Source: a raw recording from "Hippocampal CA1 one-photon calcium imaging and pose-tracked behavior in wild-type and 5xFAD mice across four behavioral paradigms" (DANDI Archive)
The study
A collection of 201 sessions from 47 mice in open-field and contextual fear tasks, made for asking how CA1 cells represent place, movement, objects and context across days, genotypes and treatments (saline or MK-801).

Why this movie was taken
It is one session of many, not chosen for its content. Mouse F20, a 12-month-old female 5xFAD (amyloid Alzheimer's model), freely explores a round 98 cm arena on day 1 of 3, with no injection that day. GCaMP6s (AAV, CAG promoter) brightens as calcium rises in active neurons, viewed through a GRIN lens. Left: fluorescence. Right: local rise above each pixel's 30th percentile, diffuse background removed, so field-wide changes show only on the left. The clip covers 59.43 s from 655 s into the session; 178 frames, each averaging 10 (about 0.34 s), so fast events are blurred. Pixels 2 µm. The authors motion-corrected the video; lossy compression leaves blocky texture. Behaviour is not shown: speed was mostly 1-2 cm/s until 20 s, variable to 50 s, then 17-24 cm/s; rearing scored at 22.1-23.4, 24.8-27.6, 28.3-29.3, 45.4-46.6 and 48.4-52.6 s.

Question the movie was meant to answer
Which CA1 cells are active, when, and does their activity relate to the mouse's movement, rearing or position?

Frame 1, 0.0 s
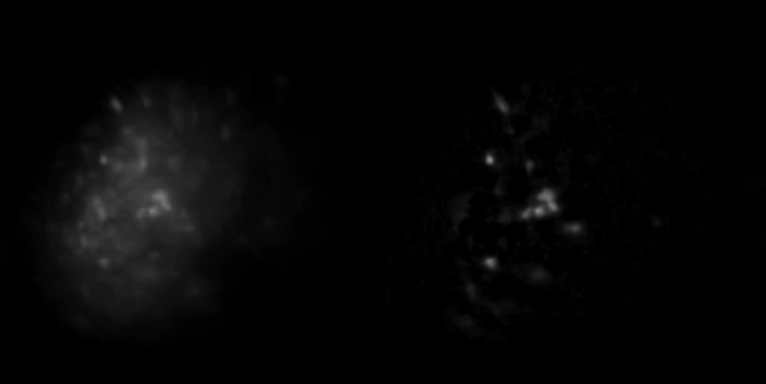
CA1 pyramidal neurons form a densely packed sheet, taking input from CA3 and entorhinal cortex under the control of local interneurons. When a cell fires, especially in a burst, calcium enters its soma and GCaMP6s brightens, then fades over about a second or more, so each signal is a smoothed trace of recent spiking. Because CAG is not selective for pyramidal cells, some labelled cells could be interneurons. In other work, many CA1 cells fire only at particular places during running, whereas small groups reactivate together in sharp-wave ripples during rest. The recording asks which cells join in as this mouse goes from near-stillness through rearing to running; at 12 months, 5xFAD mice typically have heavy amyloid and altered hippocampal excitability.

At the start the mouse is almost still and activity is sparse. A central cluster of perhaps four or five touching, soma-sized sources stands above its local baseline, along with a few isolated cells around it, while most of the labelled field is near baseline. The cluster's neurons may be co-active, but light spreading between neighbours could exaggerate this. Diffuse fluorescence in the raw view probably comes from neuropil and out-of-focus cells. One frame cannot show whether these calcium signals are rising or decaying, or tie them to place.

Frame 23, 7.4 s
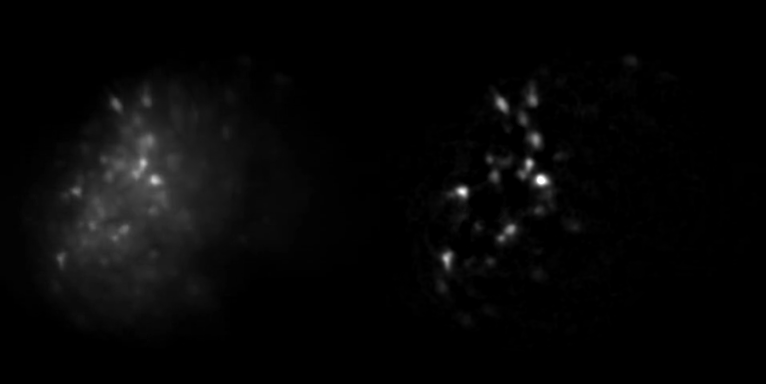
CA1 neurons are being recruited in small groups while the mouse barely moves. Between 0.3 and 1.7 s, a string of six or so cells from the top edge into the centre brightens in a stagger: the first top-edge cell and two central ones lead, and a second top-edge cell is among the last. Their calcium then decays slowly, losing half its rise in about 2 to 5 s, longer than a single brief burst usually leaves GCaMP6s bright, so some cells probably kept firing. In the original central cluster the lower cells fade steadily, but its upper cell climbs until about 1.0 s before fading, so the cluster was not simply decaying at the start.

A second group followed: a cell toward the left and a close pair below the centre were active by 6.0 s, and a left-edge cell by 6.7 s. At 7.1-7.4 s the brightest cell of the first group and some of its neighbours rose again, while others kept fading, so renewed firing was selective rather than field-wide.

Reactivation during sharp-wave ripples could recruit such groups. A change of place is less likely, because the mouse stayed in the wall zone at 1-2 cm/s, but shared tuning to that location remains possible; field potentials and exact position are not available.

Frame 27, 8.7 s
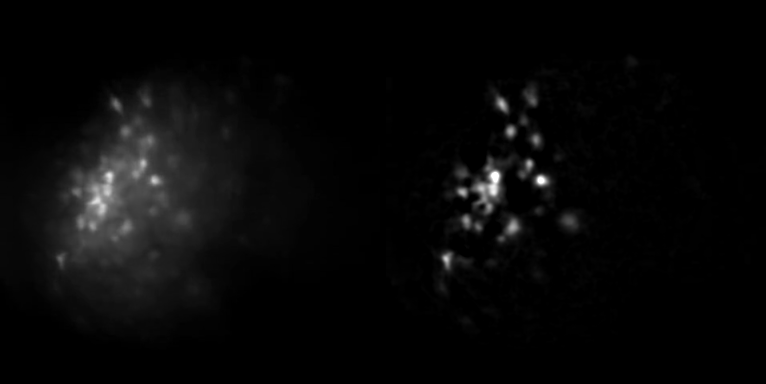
A dense patch of CA1 neurons left of centre is being recruited over about a second, and calcium is still climbing in it while the mouse is probably barely moving. One cell leads, already rising at 7.7 s and bright by 8.1 s. The neighbour just below follows, then by 8.4-8.7 s several touching sources farther down and to the left. The raw fluorescence rises there too, though overlapping light makes cell counts uncertain.

This is not a simple spreading wave: a separate cell above and a blurred, probably deeper or out-of-focus source to the right also brighten from about 8.1 s. Meanwhile the earlier left-hand cell fades, and the brightest cell of the first group stays high.

CA1 pyramidal cells excite one another only sparsely, so shared CA3 drive or locally reduced inhibition is more likely than cell-to-cell spread. The staggered onsets fit a single brief ripple poorly, but successive ripples remain possible. Amyloid-related hyperexcitability could contribute, but plaques are not visible here.

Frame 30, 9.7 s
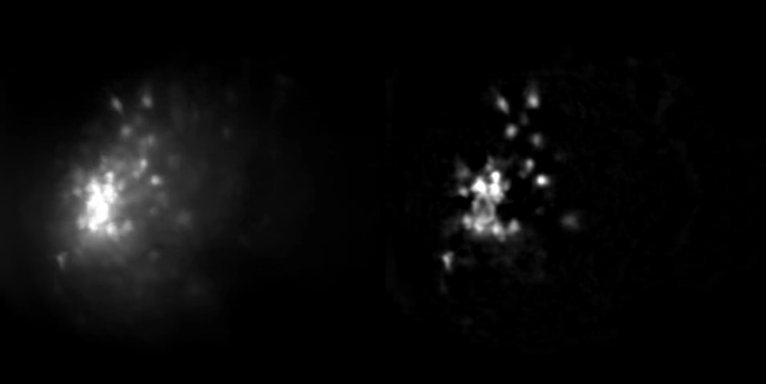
The dense CA1 patch has moved from staggered recruitment into a strong, shared calcium rise. Cells in its core brighten together by 9.1 s and climb steeply by 9.4 s. Sources at its upper-left and lower-right edges join, and by 9.7 s the raw core is too bright to separate individual cells. A haze grows around it, probably from neuropil calcium and scattered somatic light. The core looks hollow in the processed view because background removal suppresses such broad signals.

Most cells outside the patch change little, so this is neither field-wide arousal nor general brightening. A build-up lasting about two seconds suggests repeated firing or sustained calcium entry rather than one brief ripple. My earlier preference for shared CA3 drive over local spread now looks too confident. Focal hyperexcitability in this 5xFAD mouse could contribute, as could the slow, local calcium waves reported elsewhere after viral GCaMP expression in hippocampus; these frames do not distinguish them.

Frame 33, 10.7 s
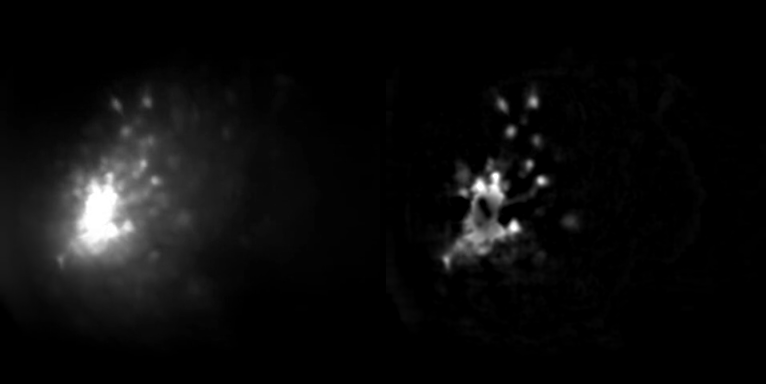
The dense CA1 patch is now recruiting tissue along its lower margin, so the event has become a directional spread. By 10.1 s a diffuse glow forms just below the core. Its brightest part then extends down and to the left by 10.7 s, advancing roughly tens of micrometres in a second, though scatter from the very bright core probably exaggerates this. Two cells at the lower-right edge climb in turn, the nearer by 10.1-10.4 s and the farther by 10.4-10.7 s. The upper margin barely advances, and cells beyond it hold steady or fade slightly.

A thin strand from the core toward the isolated cell on the right also strengthens, possibly a calcium-filled dendrite or axon.

An outward-moving edge weakens my 8.7 s view that this was not a spreading wave. A local calcium wave now looks more likely than place coding; released glutamate or potassium could carry it between neighbours. A seizure-like focus or early spreading depolarization remains possible without electrical recording.

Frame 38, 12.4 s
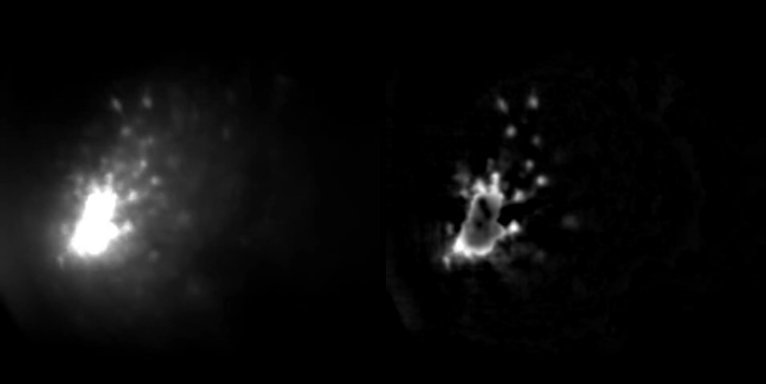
The CA1 calcium event is filling in its lower flank more than pushing outward, and its advance slows. The patchy glow at the lower margin at 10.7 s becomes a continuous, strongly lit zone by 11.4-11.8 s, strongest at the lower-left corner, and the raw core enlarges the same way. From 12.1 to 12.4 s the outline barely moves. Calcium thus stays high for seconds, suggesting continued firing or entry outpacing clearance; with the raw core clipped white, its peak cannot be judged.

A soma-sized source emerges on the strand to the right from 11.1 s and strengthens through 12.4 s, so the strand I called a possible dendrite or axon was probably partly this cell and its process. A faint source also appears beyond the left edge by about 12 s.

Cells farther above hold or fade slightly, and the blurred right-hand source fades, so recruitment stays local. The slowing is less like spreading depolarization, which usually keeps advancing, but does not exclude it.

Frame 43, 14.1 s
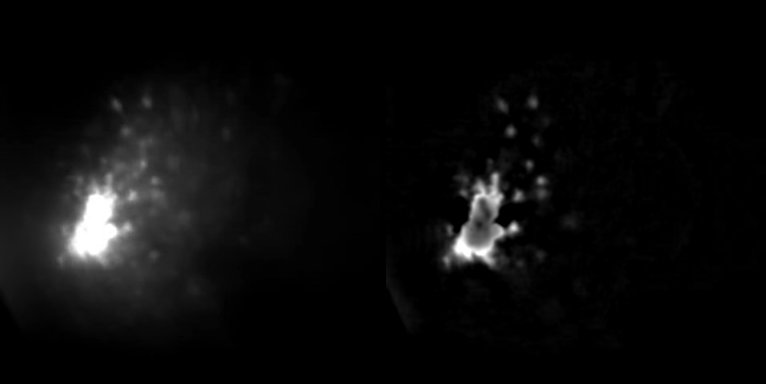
The CA1 calcium event has passed its peak and is starting to recede, with clearance now outpacing entry in much of the patch. The clipped raw core is largest at about 12.4 s and has lost nearly a fifth of its area by 14.1 s. The upper part leads: its clipped area was already shrinking by about 12 s and is down by more than a third at 14.1 s, while the lower part has lost little over a tenth. By 14.1 s spots inside the lower core drop out of clipping and the surrounding haze has dimmed. The upper part, recruited first, thus retreats first, while the lower margin stays bright and gains a small projection by 14.1 s. This order fits a passing wave, although the receding haze also lets the background-removed margin stand out more.

The lower-right edge cell and several cells above decline gradually, consistent with reduced firing and slow GCaMP6s decay. One exception is a source beside the patch's upper right, just below an already active cell, which brightens at 13.8-14.1 s, so new activity continues locally.

Retreat without wider invasion favours a self-limited local event over spreading depolarization. Its cause remains unresolved, and the mouse was still barely moving.

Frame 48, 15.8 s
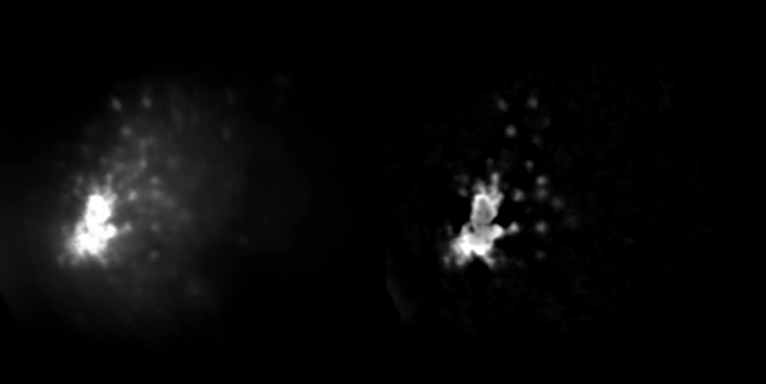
The CA1 patch is now in steady but uneven clearance, and the decline has become faster in its lower part than in its upper core. From 14.8 s a gap opens on the left between the two. By 15.4-15.8 s the lower part has broken into mottled, roughly soma-sized spots, while the upper core, though its clipped area is also still shrinking, stays compact. Fading neuropil calcium and scattered light probably let individual cell bodies show again, and some somata may still be firing or clearing calcium slowly. The late-recruited lower flank began its retreat later but is now catching up, which weakens the "first recruited, first to retreat" order I took at 14.1 s as support for a passing wave.

Two separate cells to the patch's right begin new calcium rises, one from about 15.1 s and one just above it by 15.4-15.8 s. The lower-right edge cell fades, and most cells above hold or dim slightly. Ordinary sparse firing can therefore continue nearby, with no sign of field-wide silencing, so spreading depolarization looks still less likely.

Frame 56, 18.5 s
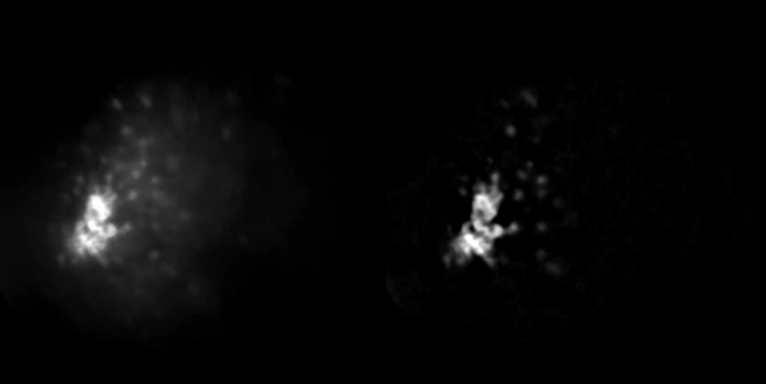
CA1 calcium is still clearing slowly from the patch, in the upper core and the lower part alike. The upper core's clipped area keeps shrinking, as it has since about 12 s, but more slowly than the lower part's, and by 18.1-18.5 s roundish, soma-sized sources separated by darker gaps show in both halves. The gaps could be less active or unlabelled cells. The outline barely contracts, so the same tissue is dimming in place as the surrounding haze fades. About six seconds after its peak the patch is still far above its neighbours, longer than a brief burst would usually leave GCaMP6s bright. Residual firing, slow calcium extrusion or indicator saturation could each prolong it; clipping prevents a fair decay rate.

Elsewhere, sparse recruitment continues: a blurred, probably out-of-focus source appears well to the patch's lower right by 16.8 s, a faint one beside the right-hand top-edge cell by 18.1 s, and a small cell above and right of the patch by 18.5 s. These scattered onsets show no renewed spread from the patch; the mouse was still moving slowly.

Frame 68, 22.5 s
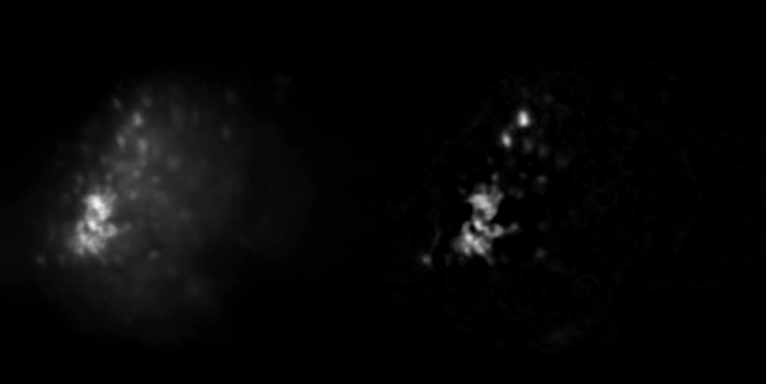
CA1 is shifting from the lingering patch event toward discrete firing in separate cells, as the mouse's speed becomes more variable after 20 s. A cell well above the patch brightens by 20.5 s beside an already fading neighbour and strengthens by 21.2 s; a second, just above it, follows by 21.8 s and is the brighter of the two by 22.5 s, as the first starts to dim. Such staggered, compact rises fit brief bursts in individual neurons. Both begin before the rearing scored at 22.1 s, so rearing itself cannot have started them; changed movement, position or preparation to rear could.

At the patch's lower left, a separate cell becomes clear by 21.2 s along with a thin strand running up beside the patch, possibly its dendrite or axon.

The patch keeps dimming in place, its lower half more than its upper core. A small projection at the core's left edge by 21.8 s may be one newly active cell, but there is no renewed wave.

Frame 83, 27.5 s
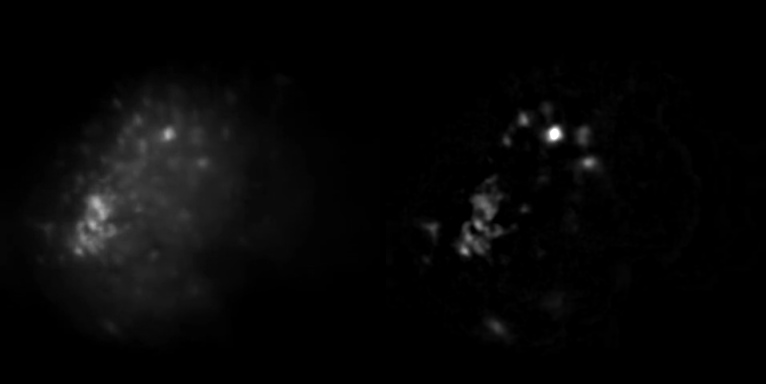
CA1 recruits a scattered group of cells during the second rearing bout, while calcium clears from the cells active earlier. Through 24.2 s the pair above the patch simply fades, and the first bout, scored at 22.1-23.4 s, brings no comparable recruitment. At 24.8 s a branched source appears left of the patch, with a small cell to the patch's right. By 25.9 s four sources up and to the right of the patch are active, along with blurred, probably out-of-focus ones near the bottom edge. One of the four keeps climbing through 26.9-27.5 s, suggesting sustained or repeated bursting, while its companions level off or dim.

Near-joint onsets in separated cells suggest shared input rather than contact spread. Rearing could supply it through changed posture or sensory input, but position may also have changed, and one bout cannot separate these.

The branched source's shape suggests a soma with proximal dendrites, although an astrocyte is possible if CAG labelled one. The patch keeps dimming in place and its outline hardly changes, so the new group is not a renewed wave.

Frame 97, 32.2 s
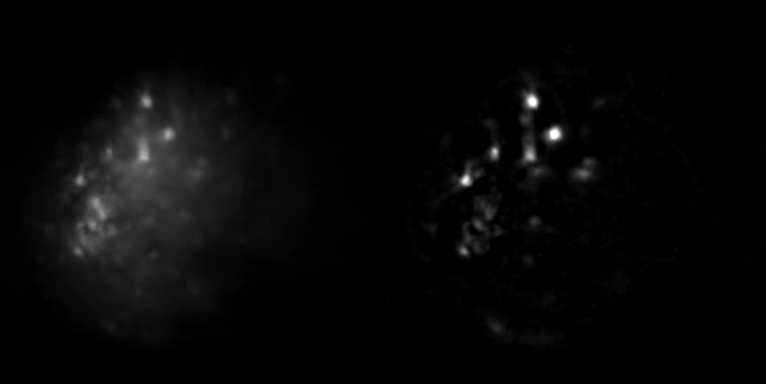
CA1 is recruiting a new, staggered set of neurons around and just after the end of the third rearing bout (28.3-29.3 s), while most of the previous group clears calcium. Most of the set rises after the bout, so rearing is not a consistent trigger. The same moment brought another change: the mouse left the wall zone at 28.3 s and sped up to about 9 cm/s, so new places could also have driven these cells.

By 29.6 s two cells above the patch are rising. A cell near the top edge and a fainter one just above and left of the patch follow by 30.6 s, and both are bright by 31.6 s. An elongated source then strengthens below the top cell by 32.2 s, as the first of the set dims. Onsets jump between separated sites, so input reaching different cells in turn, perhaps as location changes, fits better than contact spread. Fine processes on the left-hand cell suggest calcium also entered its dendrites.

At 32.2 s the raw haze around the elongated source rises too, probably from active neuropil or deeper cells. The brightest earlier cell peaked near 28 s and is slowly losing calcium, having lost about a quarter of its rise, and the patch keeps fading in place.

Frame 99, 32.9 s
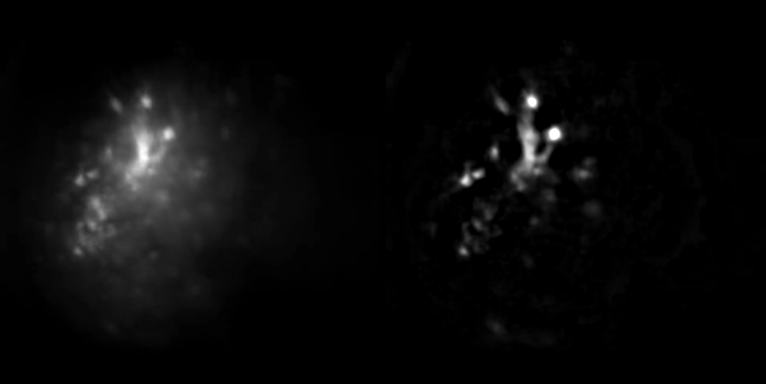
CA1 is starting a second local calcium surge, above and to the right of the fading patch. The elongated source brightens steeply along its length by 32.6 s. A curved arm then links its lower end to the bright cell on the right, and by 32.9 s the glow extends down and left, with small soma-like spots within it. The raw haze rises around it, probably from neuropil calcium and scattered light. The bright cell, which had been dimming, also rises again as the surge starts, though glow from the surge may exaggerate this.

At over 100 µm long and much thicker than one dendrite, the structure is probably several overlapping cells or processes, so calling it one source now looks too simple. The arm could be a dendrite of the bright cell; astrocytic calcium is also possible. The outward growth resembles the patch event's early phase and weakens my preference at 32.2 s for separate inputs, at least here.

Separate recruitment continues: an elongated cell left of the top-edge cell and a neighbour beside the left-hand cell both brighten. The old patch does not reignite, and no rearing is scored.

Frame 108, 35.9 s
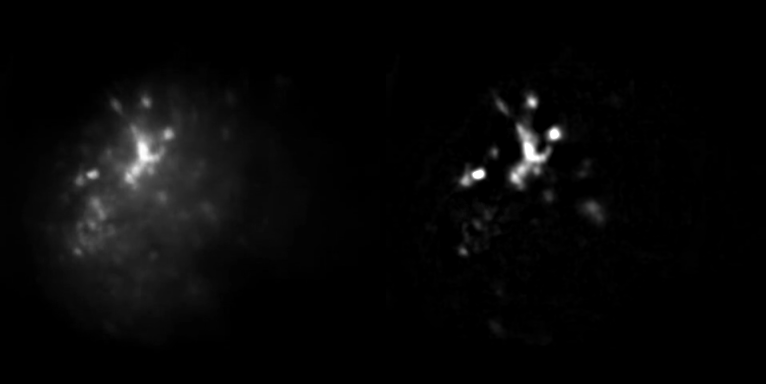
The second CA1 calcium surge peaks quickly and then begins clearing in place, so it stays a confined event. The glow reaches down and left by 33.6 s, where soma-like spots brighten, and the raw core, clipped white from 32.9 s, covers most tissue at about 33.9 s. The haze then fades first, leaving a sharper branched structure, probably because neuropil calcium clears while the densest sources stay high. Its outline gains almost nothing after 33.9 s, making this surge smaller and shorter in its spread than the patch event.

As the haze clears, the curved arm looks strongest where it meets the core and fades toward the bright right-hand cell. This weakens my 32.9 s suggestion that it is that cell's dendrite, although the cell did rise with the surge. A thin strand from the upper end toward the elongated top-left cell could be a process of either.

Separately, the right-hand member of the left pair keeps climbing until about 34.6 s, as its partner begins to dim, and a blurred source at the lower right rises by 33.2-33.6 s and extends by 35.3 s. Individual recruitment thus continues without any scored rearing.

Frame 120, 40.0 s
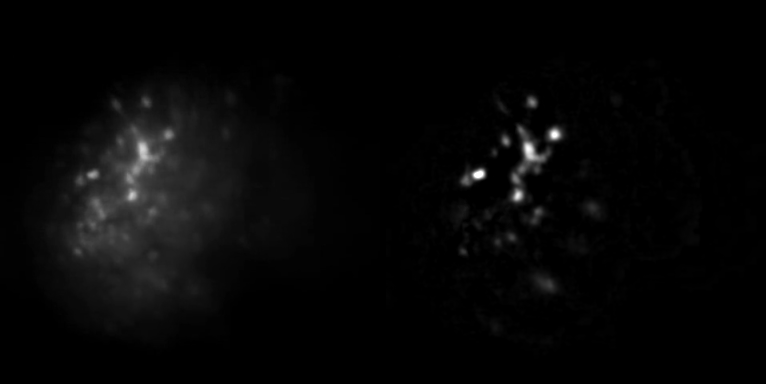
CA1 is clearing calcium from the second surge while a staggered series of separate cells starts firing, with no rearing scored. The branched core dims slowly in place and is still well above its level before the surge at 40.0 s. Its lower arm thins into soma-sized spots, suggesting that several cell bodies contributed to the glow.

A pair below and right of the surge begins to rise from 36.6-37.3 s, peaks near 37.9 s and then fades. A cell left of the core appears at 37.3 s, as does a blurred, probably deeper source near the bottom. A compact cell at the surge's lower tip climbs from 37.3 s to about 39.3 s, and two small spots appear near the old patch's right side by 40.0 s.

The tip cell could be late recruitment by the surge, but it rises while the tissue beside it dims, and similar onsets occur far away, so independent input is at least as likely. Changing location is a poor source for the first of these onsets, because the mouse moved at only 1-2 cm/s from 34 to 38 s; reactivation during near-stillness fits better, but field potentials were not recorded. The brightest cell of the left pair fades slowly, having lost about a quarter of its peak brightness, consistent with slow clearance or weakening bursts.

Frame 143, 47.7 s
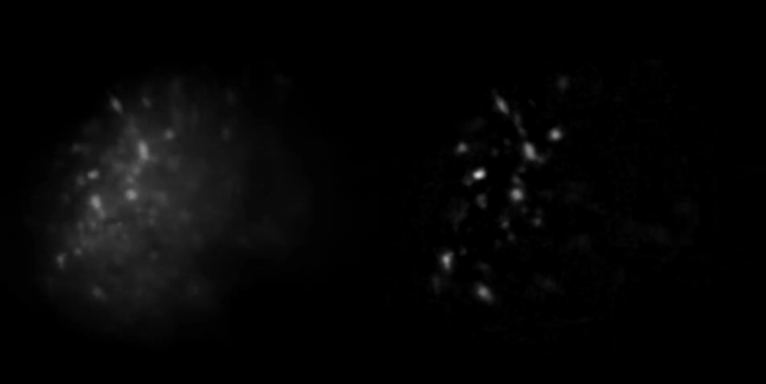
CA1 recruits a widely scattered group of neurons about two seconds before the fourth rearing bout (45.4-46.6 s), then mostly clears calcium through it. By 42.6 s a cell below the old patch is active, and a pear-shaped source at its lower-left edge is just starting to rise. A single cell inside the old patch's upper core also climbs from 42.3 s to 43.3 s while the tissue around it stays dim, so that tissue can again show ordinary single-cell activity. By 43.6 s the pear-shaped source is bright, along with the elongated top-left cell and one below and right of the surge's tip. Near-joint onsets this far apart favour shared input over contact spread, perhaps tied to location or preparation to move: the mouse then sped up to about 10 cm/s and reached the wall zone at 44.9 s. During the bout only a faint source near the top right appears, and a cell above the left pair follows by 47.7 s, so rearing looks even less like a consistent trigger.

The strand below the elongated cell brightens with it while the surge core does not, so it is more likely that cell's process. The tip cell also rises again without the core, favouring independent input. The left pair's brightest cell keeps fading, as expected if its firing has slackened.

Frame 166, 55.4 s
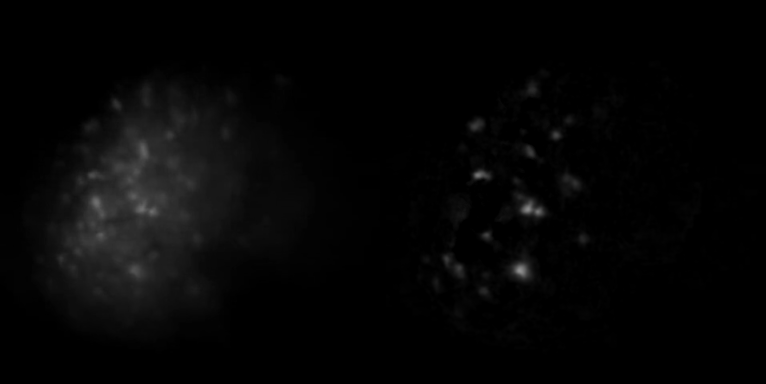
CA1 turns over its active cells as the mouse moves into fast running, with newly firing groups replacing cells that are clearing calcium. A cell at the upper left is already rising at 48.0 s, before the fifth bout is scored (48.4-52.6 s), and a neighbour touching the left pair's brightest cell follows from 48.4 s. Both are bright by 49.0 s, as the mouse leaves the wall zone. Most sources then fade through 51.7 s. Mean speed was 17 cm/s from 50 s, so at least the later part of this automatically scored bout is unlikely to be true rearing and says little about it.

By 52.4 s a source beside the top-right cell and a blurred pair to the right appear. A tight cluster of two or three cells right of the old patch rises from 53.1 s, then a bright cell below it from 54.4 s, with smaller ones scattered elsewhere. Over the same seconds the mouse runs from the centre zone (until 52.5 s) to the wall (from 53.8 s), so these separated, sequential onsets fit cells tuned to successive places. Speed could contribute, and one crossing cannot show that any cell is tied to place.

The diffuse raw fluorescence does not rise during this running, so the turnover is carried by separate cells rather than by a general rise in neuropil activity. The old patch does not reignite.

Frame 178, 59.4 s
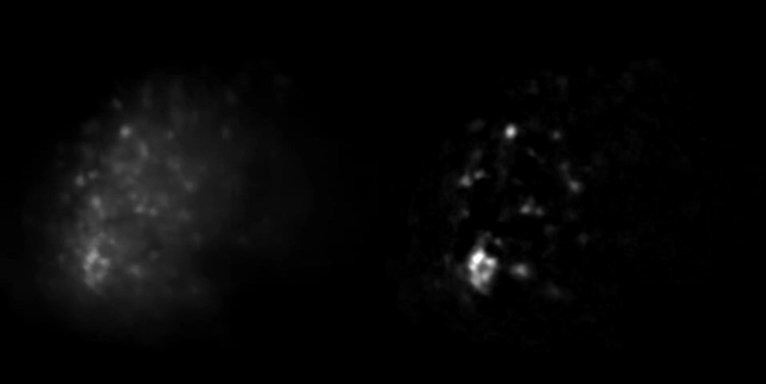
CA1 starts a third local calcium surge just below the old patch, this time while the mouse runs fast along the wall zone. One compact cell and a faint elongated strip beneath it appear by 56.4-56.7 s and climb together through 58.1 s. Recruitment then extends sideways, and by 59.4 s touching, soma-sized sources form a bright loop around a dimmer centre, also visible in the raw fluorescence; the active zone is about 100 µm long. No distinct dark spot was visible at the centre before the surge, so a large vessel there is less likely; inactive, unlabelled or out-of-focus cells could explain it, and a plaque cannot be judged without a dye.

The build-up over two to three seconds resembles the earlier surges, so near-stillness is not required for them, although this one is weaker so far and has not reached the camera's limit. A local calcium wave or focal hyperexcitability fits better than independent place cells, though shared input remains possible.

Elsewhere, the cluster right of the old patch and the cell below it fade, while a cell far above the loop rises from 58.8 s and others at left and right brighten by 59.4 s. Such scattered turnover could reflect changing place. The clip ends with parts of the surge still climbing, so its spread and clearance remain unknown.

